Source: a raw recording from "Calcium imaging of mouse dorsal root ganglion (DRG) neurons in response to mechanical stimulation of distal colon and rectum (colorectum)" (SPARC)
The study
The authors image whole DRGs ex vivo, still connected to the colorectum, while stimulating it by distension, mucosal shear or chemicals, to find which sensory neurons respond and where they lie.

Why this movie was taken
It is one of many routine recordings across mice, ganglia and stimuli, not chosen for what it shows. This is the L6 ganglion of a male mouse, 25.8 weeks, zymosan group (treatment not detailed). The file name indicates mucosal shear (fluid flow along the lining); "Lyr0" is probably a focal layer, but this is not stated. VGLUT2 sensory neurons express GCaMP6f (brighter when calcium rises); only a small share of a ganglion's neurons serve the colon. Widefield, 175 frames over about 35 s (estimated), one in 12 kept, so brief events can be missed. Onset times and scale are unknown. Top: fluorescence as deposited, reduced in size. Bottom: aligned, lightly smoothed rise over baseline relative to surroundings (white 4%); it hides field-wide changes, and movement, focus shifts or debris can light it up. Rings or crescents there are probably dust.

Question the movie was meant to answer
Do any neurons in this ganglion change their calcium signal during mucosal shear, and if so which and when?

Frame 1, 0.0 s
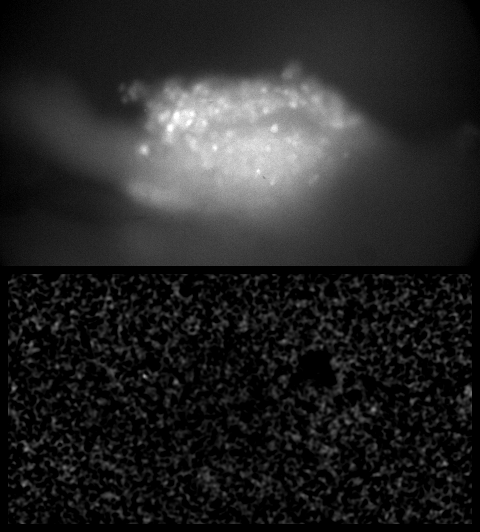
The L6 ganglion holds the cell bodies of sensory neurons. Each is pseudounipolar, with a single process that splits into one branch to the periphery and one to the spinal cord. Here rounded somata crowd the ganglion's surface, and dimmer tissue tapering away at either end is probably nerve or root. Spikes started by force on a colonic ending travel along the axon and can invade the soma, where voltage-gated channels admit calcium and GCaMP6f brightens. A soma's flash therefore reports that its distant ending has fired. Shear along the mucosa should favour endings in or near the lining, and since few L6 neurons serve the colon, I would expect only scattered responders, if any. Zymosan may have altered their sensitivity, but this recording alone cannot show that.

For now the ganglion looks quiet: no discrete soma-shaped rise stands above the grainy noise in the baseline-corrected view. Some somata are bright in raw fluorescence, but that may reflect reporter level, resting calcium or depth in focus rather than firing. One patch in the upper ganglion, toward its tapering end opposite the brightest cluster, sits below its baseline. A neuron there may brighten later and so have raised the reference, though movement or focus could do the same.

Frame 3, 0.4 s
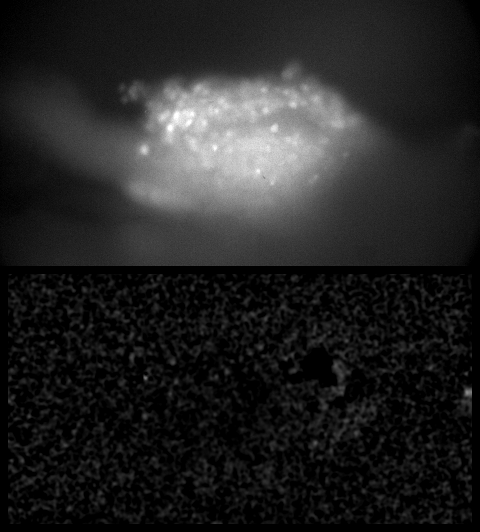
The ganglion stays quiet over these 0.4 s, with no soma showing a calcium rise that outlasts the noise. GCaMP6f typically brightens within a fraction of a second of a spike burst, so a strong volley arriving now should have begun to show. Either the shear has not started, or it is not yet driving neurons in this focal plane.

The below-baseline patch persists, with a faint bright crescent along its side nearer the tapering end. The ganglion is almost motionless here, so a moving shadow is a poor explanation. The patch is wider than one in-focus soma, but a large or slightly defocused neuron that is at rest now and brighter at another time would leave such a hollow, because its own activity would raise the reference it is compared with. A fixed shadow remains possible. A tiny speck at the edge of the brightest cluster persists, but it is smaller than a soma and fluctuates, so I would not count it as a responder.

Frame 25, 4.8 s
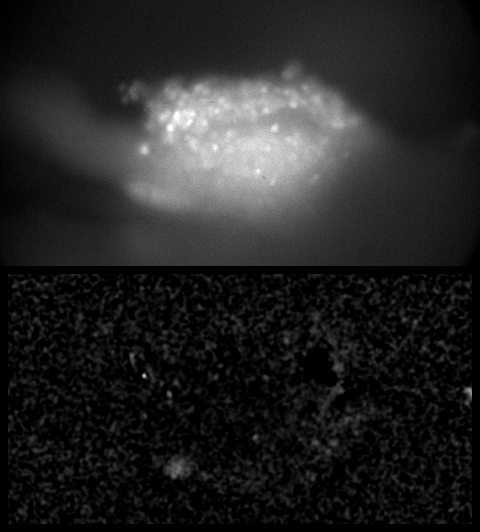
A neuron lying out of focus near the ganglion's lower margin has probably fired, the first candidate for activity here. Between 2.6 and 3.4 s a soft-edged patch rises above baseline beside the blurred lobe near the thicker nerve trunk, and it stays up through 4.8 s. A rise within about a second followed by a plateau fits spikes loading the soma with calcium. The patch is several somata wide, as expected if one deep cell's light is scattered and defocused, though a few neighbours firing together could look alike. That dilution would also explain why the rise is only a percent or two. The ganglion hardly moves in these seconds, so displacement is an unlikely cause.

From about 3.8 s a fainter, compact spot also rises in mid-ganglion, beside a small bright body, and flickers through 4.8 s. A second neuron may be firing in short bursts there. With the tissue still and the stimulus time unknown, both could be spontaneous, and I cannot attribute either to shear. The tiny speck remains too small for a soma.

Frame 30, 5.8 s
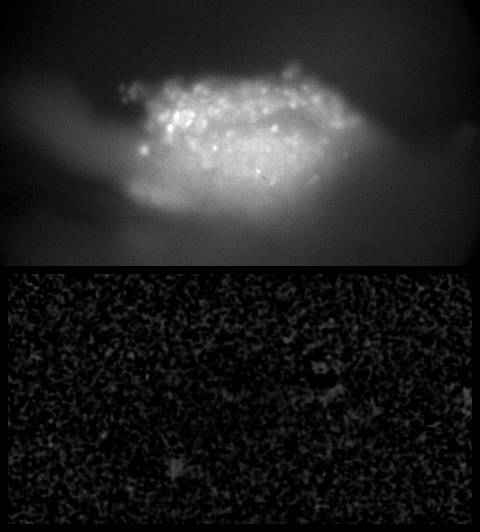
The ganglion starts to move, and in the same moment a neuron near its tapering end begins to load calcium. Between 5.4 and 5.8 s the speck by the brightest cluster, a glow outside the ganglion and the haze near the tapering end all fade, and the somata begin to soften. The glow lies where there are no cell bodies, so these joint changes report displacement or defocus. Flow starting in the attached colorectum might tug the tissue, but that is a guess.

The new event is different in place and form. Within the former below-baseline area a soma-sized ring appears at 5.8 s, where a round body lies in raw fluorescence, and the site climbs steadily relative to its surroundings after 5.6 s. Cytosolic GCaMP6f brightening around a dimmer nucleus would look like this. It is still only a frame or two old, so a shadow cannot be excluded from this moment alone.

The lower-margin patch dims gradually but remains visible, as expected if that deep cell is clearing its calcium.

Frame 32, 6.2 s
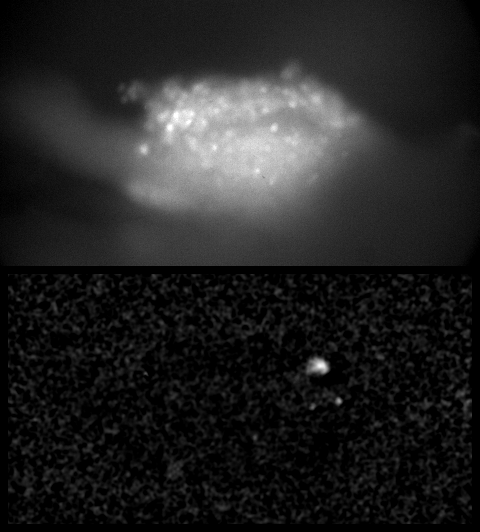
Several neurons near the tapering end have begun to fire within about half a second of the ganglion starting to move. The ring of 5.8 s fills in by 6.0 s, and the core of this large soma gains about a tenth in brightness over its surroundings by 6.2 s. Such a climb fits a volley of spikes admitting calcium faster than the soma can clear it. The patch is wider than a typical in-focus soma and lopsided, so one blurred large cell, perhaps with a close neighbour, is likely.

Two smaller spots join it deeper in the ganglion, the one nearer the tapering end by 6.0 s and the other by 6.2 s. They are slightly smaller than the well-focused somata, which suits small neurons; most colorectal neurons are small or medium-sized (PMC6513768). A start this close together suggests a common drive from the periphery.

The ganglion also shifts and softens now, so some displacement is mixed in. Yet well-focused somata elsewhere show no comparable gain, as they would if the shift alone were responsible. The lower-margin patch keeps fading.

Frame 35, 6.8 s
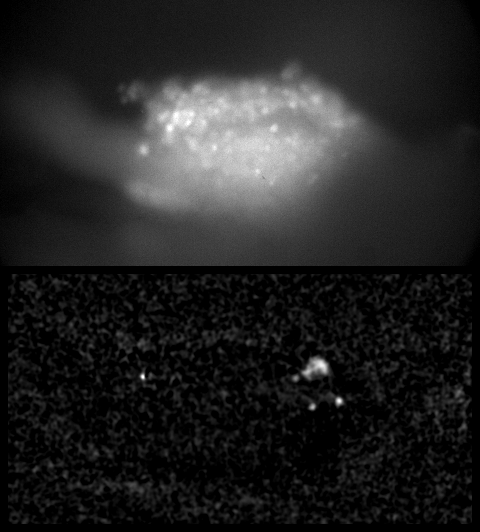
Four neurons near the tapering end are now raising their calcium together. Both deeper spots stay round and fixed while climbing from 6.2 to 6.8 s, the one nearer the tapering end becoming the brighter. A third compact spot beside the large soma appears by 6.4 s and climbs in the same way. Calcium still entering during continuing spikes explains these smooth rises, and the small differences in timing and speed would suit endings with different thresholds or firing rates.

The large soma has reached its plateau, and its signal now sends an arm away from the tapering end. The arm is brief and lies at a site of its own, so a close neighbour has probably fired a short burst; the outline of two touching, blurred cells would look like an arc.

The ganglion meanwhile swings by about half an image pixel, its largest excursion so far. The speck by the brightest cluster returns at 6.4 s while the glow outside the ganglion is lost, which follows that swing. The rising somata do not reverse with it, and that favours calcium over displacement.

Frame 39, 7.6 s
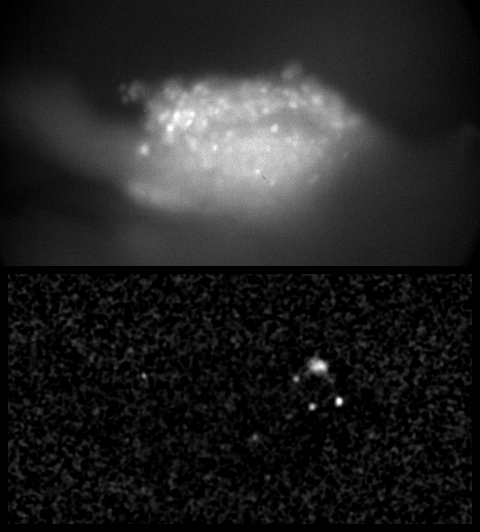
The small, round spots behave like firing neurons, because they have parted company with the signals that report movement. Between 6.8 and 7.6 s the speck by the brightest cluster fades as the ganglion swings back. Over the same time the spot nearest the tapering end keeps brightening to the 4% display ceiling, and its two fainter companions hold or rise slightly. Calcium still entering, or entry balanced by extrusion, would explain this.

The large soma holds its plateau while its trailing arm pulls in. The core hardly changes, so this looks like the neighbour's short burst ending as its calcium clears, rather than a change in the large cell. A second, fainter extension toward the bright spot has been rising since about 6.2 s and could be yet another cell, but it is too close to the large one to separate safely.

The spot in mid-ganglion, faintly visible at 4.8 s, rises again by 7.6 s. It was active before the ganglion began to move, so it need not belong to this group.

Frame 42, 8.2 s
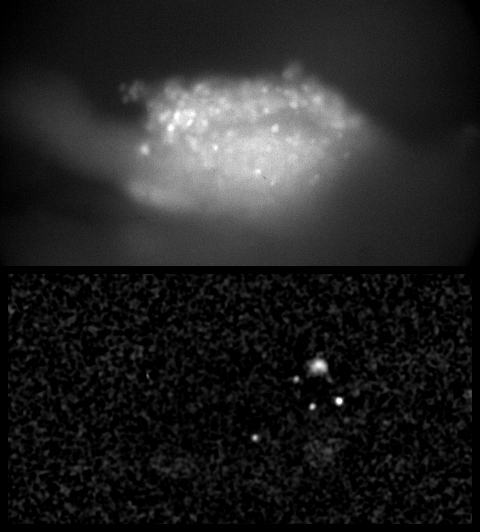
A neuron in mid-ganglion is firing another burst, on its own schedule. Its spot stays fixed and round beside a small bright body and brightens in every frame to 8.2 s, a climb that fits calcium entering with continuing spikes. The same site flickered at 4-5 s, before the ganglion moved, so this is better read as irregular or spontaneous activity than as a late member of the group near the tapering end.

That group holds its brightness. The large soma and the three compact ones show no net loss of calcium, so their drive is continuing.

Two broad, dim hazes appear in the lower ganglion by 8.0 s, the speck by the brightest cluster disappears, and the somata look as crisp as they did at the start. The ganglion has swung back close to its resting position and focus. If displacement had lit the four candidate somata, they should have dimmed now. They do not, which is strong evidence that their calcium really is raised.

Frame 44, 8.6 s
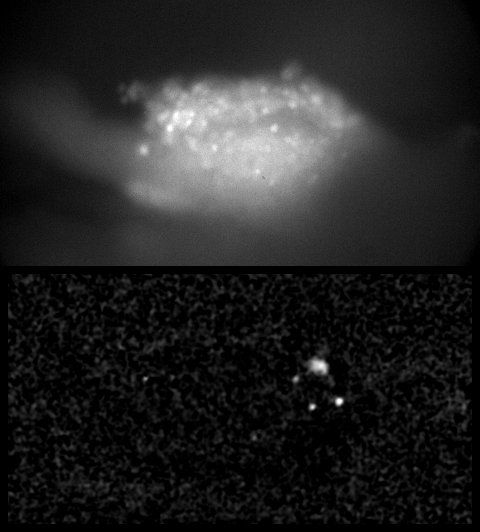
The mid-ganglion neuron's burst is ending. Its signal dims by 8.4 s and is almost gone by 8.6 s, a fall over a few tenths of a second. In this kind of ganglion GCaMP6f can resolve single spikes at up to about 4 Hz (PMC6513768), so a short burst that stops could fade this fast without the cell leaving focus.

The two lower hazes vanish over the same time and the ganglion's somata soften by 8.6 s, because the tissue swings away from its resting position again. The mid-ganglion spot lost brightness alongside them, so movement cannot be excluded from these frames alone, but it also rises and falls at other times without such a swing.

The neurons near the tapering end hold through both phases of the swing. The large soma and the three compact spots are as bright in the softened image as in the crisp one. Calcium maintained by continuing spikes would be indifferent to the tissue's position in this way; a displaced edge would not. The speck by the brightest cluster, in contrast, goes and returns with the movement.

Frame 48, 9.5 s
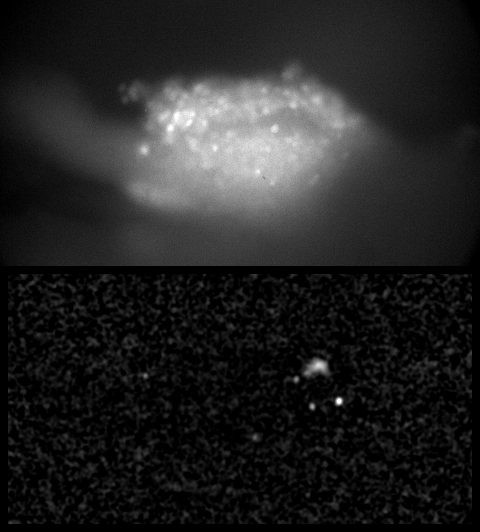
One of the active neurons, the dimmer of the two deeper spots, is probably firing more slowly, a first hint of adaptation. Its signal fades by about a fifth after 8.9 s without changing place, as expected if spiking slows and pumps extrude calcium faster than channels admit it. It stays well above its starting level, so the cell has not recovered. The neighbour nearer the tapering end stays at the display ceiling, which may hide a modest decline, and the companion beside the large soma weakens slightly.

The large soma's signal opens into an arc again by 9.5 s. The arm reappears at the same place as at 6.8 s, while the large cell's core changes little, so the close neighbour has probably fired a second short burst. The mid-ganglion cell also flickers back weakly by 9.5 s.

These changes differ from cell to cell in direction and timing. A single movement of the ganglion would not readily produce that pattern, whereas neurons with separate endings would.

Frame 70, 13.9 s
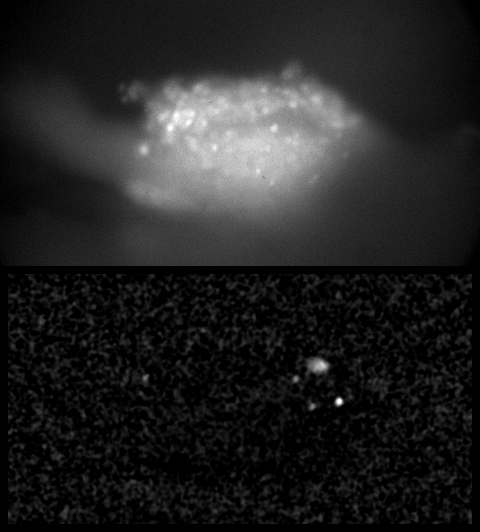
The neurons near the tapering end sustain their calcium for the whole 4.4 s while the ganglion rocks beneath them. The rocking is regular: the somata sharpen near 9.7, 11.1, 12.3 and 13.5 s, about every 1.2 s, although with one frame in 12 kept the true rhythm could be faster. The speck by the brightest cluster blinks with it. A pulsing flow in the colorectum might drive this, but that is a guess.

The large soma, the bright spot and the two weaker spots do not blink with the rocking. They look raised whether the tissue is at its resting position or displaced, so continued firing, as in slowly adapting afferents under steady stimulation, explains the plateau better than movement. Slow calcium clearance may help to hold it.

The cells are not identical. The deeper spot fades gradually, as if its firing slows. The large soma's close neighbour pulses briefly near 12.5 s, turning the outline into an arc. The mid-ganglion cell flickers weakly until about 12 s and then falls silent.

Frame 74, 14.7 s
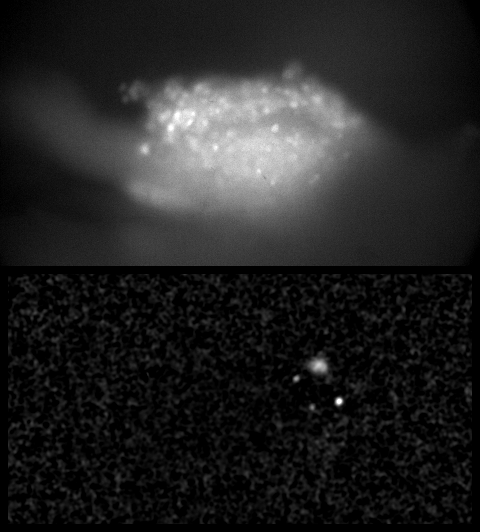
The same neurons keep their calcium raised and no new one joins over these 0.8 s. The bright spot nearer the tapering end remains round and fixed at the display ceiling, so continued firing and slow clearance still cannot be separated in that cell.

The two weaker cells diverge slightly: the deeper spot fades while the companion beside the large soma holds or brightens a little. Both changes are close to the noise, but the deeper cell's is part of a slow decline since about 9 s, which suits an ending that adapts faster than its neighbours.

The speck by the brightest cluster vanishes by 14.5 s and the somata are crisp at 14.7 s, which is another return of the rocking ganglion to its resting position. The large soma becomes rounder as it comes into better focus, yet keeps the same strength. A signal that survives each return to rest is what raised calcium should give.

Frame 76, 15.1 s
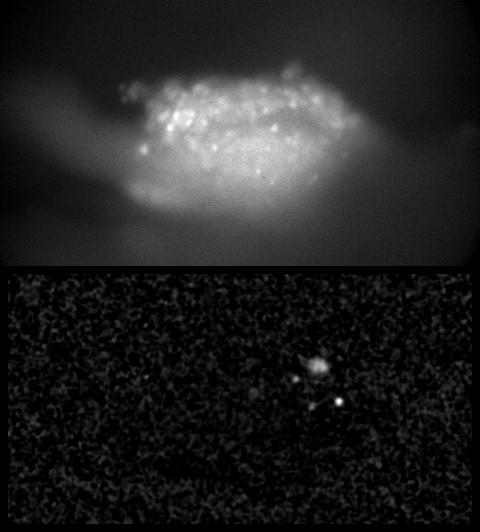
The active neurons neither stop nor gain partners over these 0.4 s; the ganglion simply swings back into its softer, displaced phase. The somata blur by 15.1 s, the large soma's signal broadens, and the speck by the brightest cluster faintly returns, as in earlier swings. The bright spot's saturated core narrows slightly, which defocus would do, so I would not read it as clearance. The companion and the faint deeper spot persist.

A dim ring appears in mid-ganglion. It lies well away from the small bright body where the flickering cell sits, so it is a different site. A soma filling with calcium around a darker nucleus could look like a ring, and a slightly deep cell would be dim, but it is new and arrives during blur, so it is only a weak candidate.

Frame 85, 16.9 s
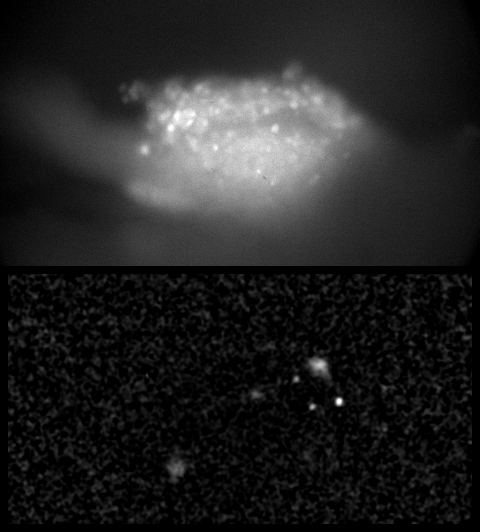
A deep neuron or small group near the ganglion's lower margin is probably firing again, beside the blurred lobe near the thicker nerve trunk. A faint signal from about 15.9 s becomes a clear, soft patch by 16.9 s, at or near the site that rose at 2.6-4.8 s. Its climb spans the rocking of the ganglion, which only adds ripples to it, so a defocused soma loading with calcium is more likely than a focus change alone. Because the earlier episode came while the tissue was still, this cell may fire spontaneously.

The mid-ganglion ring has also filled in. It brightens to a soft spot at 16.5 s and is already fading at 16.9 s, a brief rise of a percent or two that could be one short burst in a cell slightly out of focus.

Near the tapering end the large soma, the bright spot and the companion hold. The deeper spot regains brightness after its slow decline, probably because its firing picks up again; it is raised in both sharp and soft frames.

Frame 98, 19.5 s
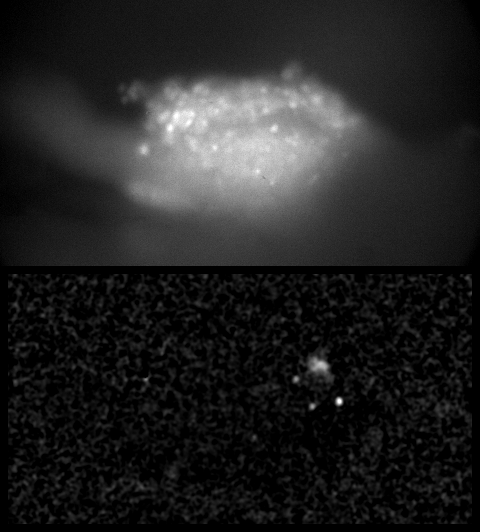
The deep neuron near the lower margin is probably clearing its calcium. Its soft patch weakens from 16.9 to 19.5 s, and the slow fall fits pumps emptying a soma after a burst. Dips at 17.3, 18.7 and 19.5 s ride on this decline and alternate with the speck by the brightest cluster, so they come from the rocking, which shifts a defocused cell in and out of view. The ring site in mid-ganglion fades by 17.3 s, ending its brief rise.

The neurons near the tapering end keep their plateau. The bright spot stays at the ceiling, the companion holds, and the deeper spot is steady apart from a short dip at 17.7 s. They have now stayed up through about a dozen swings of the tissue, so a lasting displacement is a poor explanation and sustained firing the better one.

The outline of the large soma changes again near 18.7 s, when its close neighbour brightens for a frame or two. That fits a short burst in an adjacent cell with its own ending.

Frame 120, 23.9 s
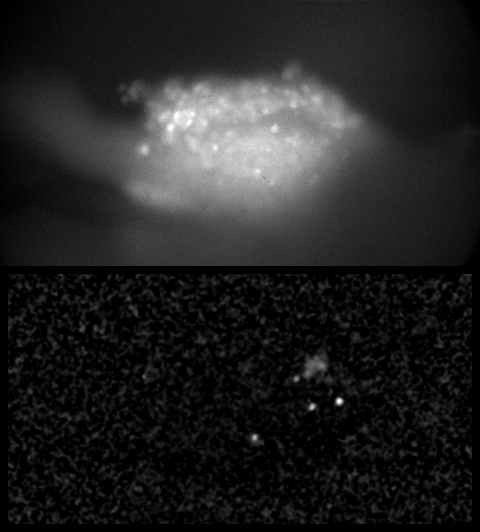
The mid-ganglion neuron beside the small bright body is becoming active again. Its signal is faint at 17.9 s and from 20.9 to 22.5 s, brightens by 23.1 s and is clear and round by 23.9 s, the strongest since 8.2 s. This is a different site from the ring that rose near 16.5 s. The climb fits spike bursts loading the soma, and it does not follow the rocking of the ganglion. Since the cell flickered before the rocking began, its timing looks irregular rather than tied to the stimulus.

The deeper spot near the tapering end brightens gradually after 20.3 s, back toward its early level, so its firing has recovered rather than adapted away. The bright spot stays at the ceiling and its companion only flickers. The large soma, in contrast, loses about a third of its rise between 22 and 24 s, as expected if its firing slows while that of its neighbours continues. Its close neighbour brightens briefly near 20.9 and again by 23.3 s, which accounts for the spreading outline.

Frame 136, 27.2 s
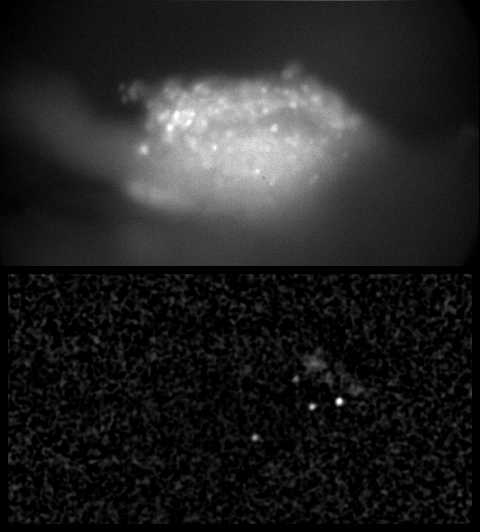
The mid-ganglion neuron keeps firing in bursts rather than loading steadily. Its signal falls by 24.5 s, partly returns at 25.5 s, fades at 26.1 s and recovers by 27.2 s. GCaMP6f is fast enough to follow separate bursts, and these ups and downs do not match the rocking.

Near the tapering end, the large soma's close neighbour fires its longest burst since 9.5 s, centred on 26 s, and the large soma itself regains some brightness before both decline. The companion beside them seems to vanish at 25.5-26.1 s. Much of that loss is only apparent, because the view shows brightness relative to the surroundings and the surroundings have just brightened; its own fluorescence dips by no more than a percent or two. It is clear again by 27.2 s.

The bright spot and its deeper neighbour stay round, fixed and undiminished. Some 20 s of raised calcium, in sharp and soft phases alike, is what slowly adapting afferents would give under a sustained stimulus.

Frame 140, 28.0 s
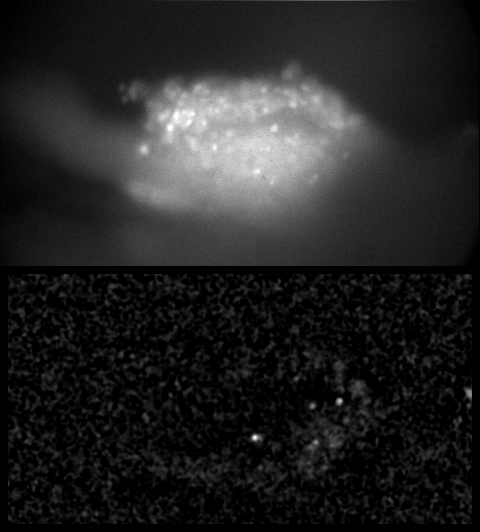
The neurons near the tapering end begin to lose calcium as the ganglion stops rocking. Until 27.6 s the bright spot, its deeper neighbour and the companion hold their plateau. After two last swings near 27.2 and 28.0 s the bright spot drops below the display ceiling, and the other two dim with it. Since these cells started together as the rocking began, a joint fall as it ends suggests that one stimulus drove both: probably the flow switching off, though its timing is not recorded.

The large soma had been fading since about 26 s and now falls further, so its firing slowed before the others stopped.

A broad haze spreads through the lower ganglion and a glow returns outside the somata. Both were present before the rocking, so they mark the tissue coming back to rest and not new firing. The mid-ganglion cell does the opposite of the group and reaches its brightest, with a short tail that the shift of the neighbouring bright body explains. Its activity again looks independent of the stimulus.

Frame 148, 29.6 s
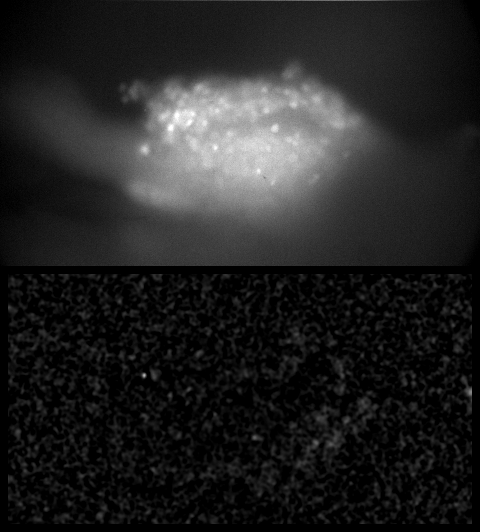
The neurons near the tapering end are clearing their calcium after their drive has stopped. The ganglion has ceased rocking and only settles slightly, yet the somata dim gradually: the bright spot loses about half of its rise by 28.2 s and two-thirds by 28.8 s. Small remainders persist at 29.6 s although they have sunk into the noise of the baseline-corrected view. A fast first fall with a slow tail fits spiking that ends, followed by pumps and stores removing the calcium that remains. A jump to a new position would have removed the signal at once and left no tail.

The deeper spot and the companion fall along with it, so these cells probably lost a shared stimulus. They returned toward rest within seconds, which suits afferents without strong after-discharge.

The mid-ganglion spot fades from 28.2 s to a faint streak by 28.6 s as its burst ends. The speck by the brightest cluster reappears and stays, and the haze toward the tapering end persists without soma outlines; both belong to the resting position.

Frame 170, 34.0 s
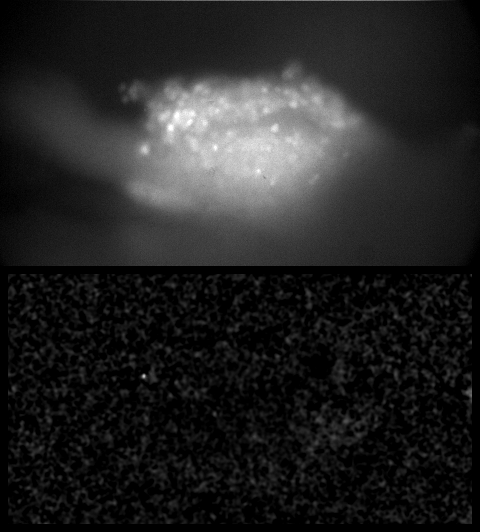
The mid-ganglion neuron fires one more clear burst, at about 29.8-30.0 s, and fades over the next second. The ganglion is still at this time, so the pulse cannot be put down to rocking. It comes after the neurons near the tapering end have switched off, which confirms that this cell follows its own irregular schedule.

Those neurons complete their recovery. In raw fluorescence the bright spot sinks to its starting level by about 31-33 s and the deeper spot approaches it by 34.0 s, a slow tail that fits calcium leaving the soma. The large soma returns most of the way, and its site reads below baseline again by 34.0 s, as before it fired; the crescent and the speck beside it show that the tissue has come back near its first position. The haze in the lower ganglion weakens by 31.0 s and has no soma outlines.

For the question asked, at least four neurons raised their calcium from about 6 to 28 s. The shear times are not recorded, but the rocking over the same period probably marks the flow.

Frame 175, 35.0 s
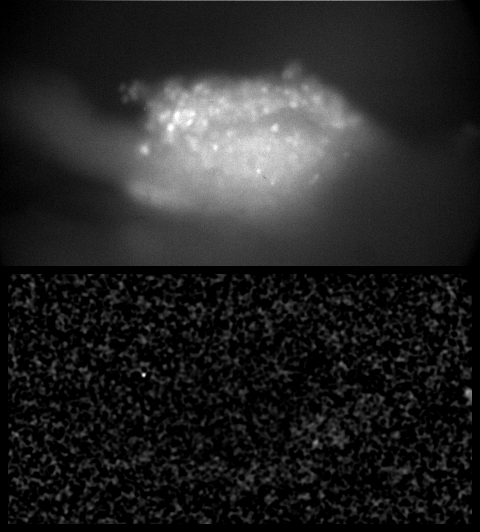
The ganglion is quiet again in this last second, with the neurons that had been active near the tapering end back at or near their resting calcium. The bright and deeper spots are indistinguishable from their starting level; the large soma and its companion sit a few percent above theirs, which could be incomplete recovery or a small residual shift.

One faint, compact spot stands out from the lower haze from about 34.4 s and holds to 35.0 s, on a small elongated bright body near the lower margin, toward the tapering end. Earlier that body brightened and dimmed with every swing of the tissue, so it is probably being lit by position or focus here too, and I would not count it as a neuron firing.

The glow well outside the somata and the haze persist, as they did before the rocking began. The below-baseline area is clear at 34.8 s but lost at 35.0 s, when the noise also becomes grainier, so this says nothing about calcium there.

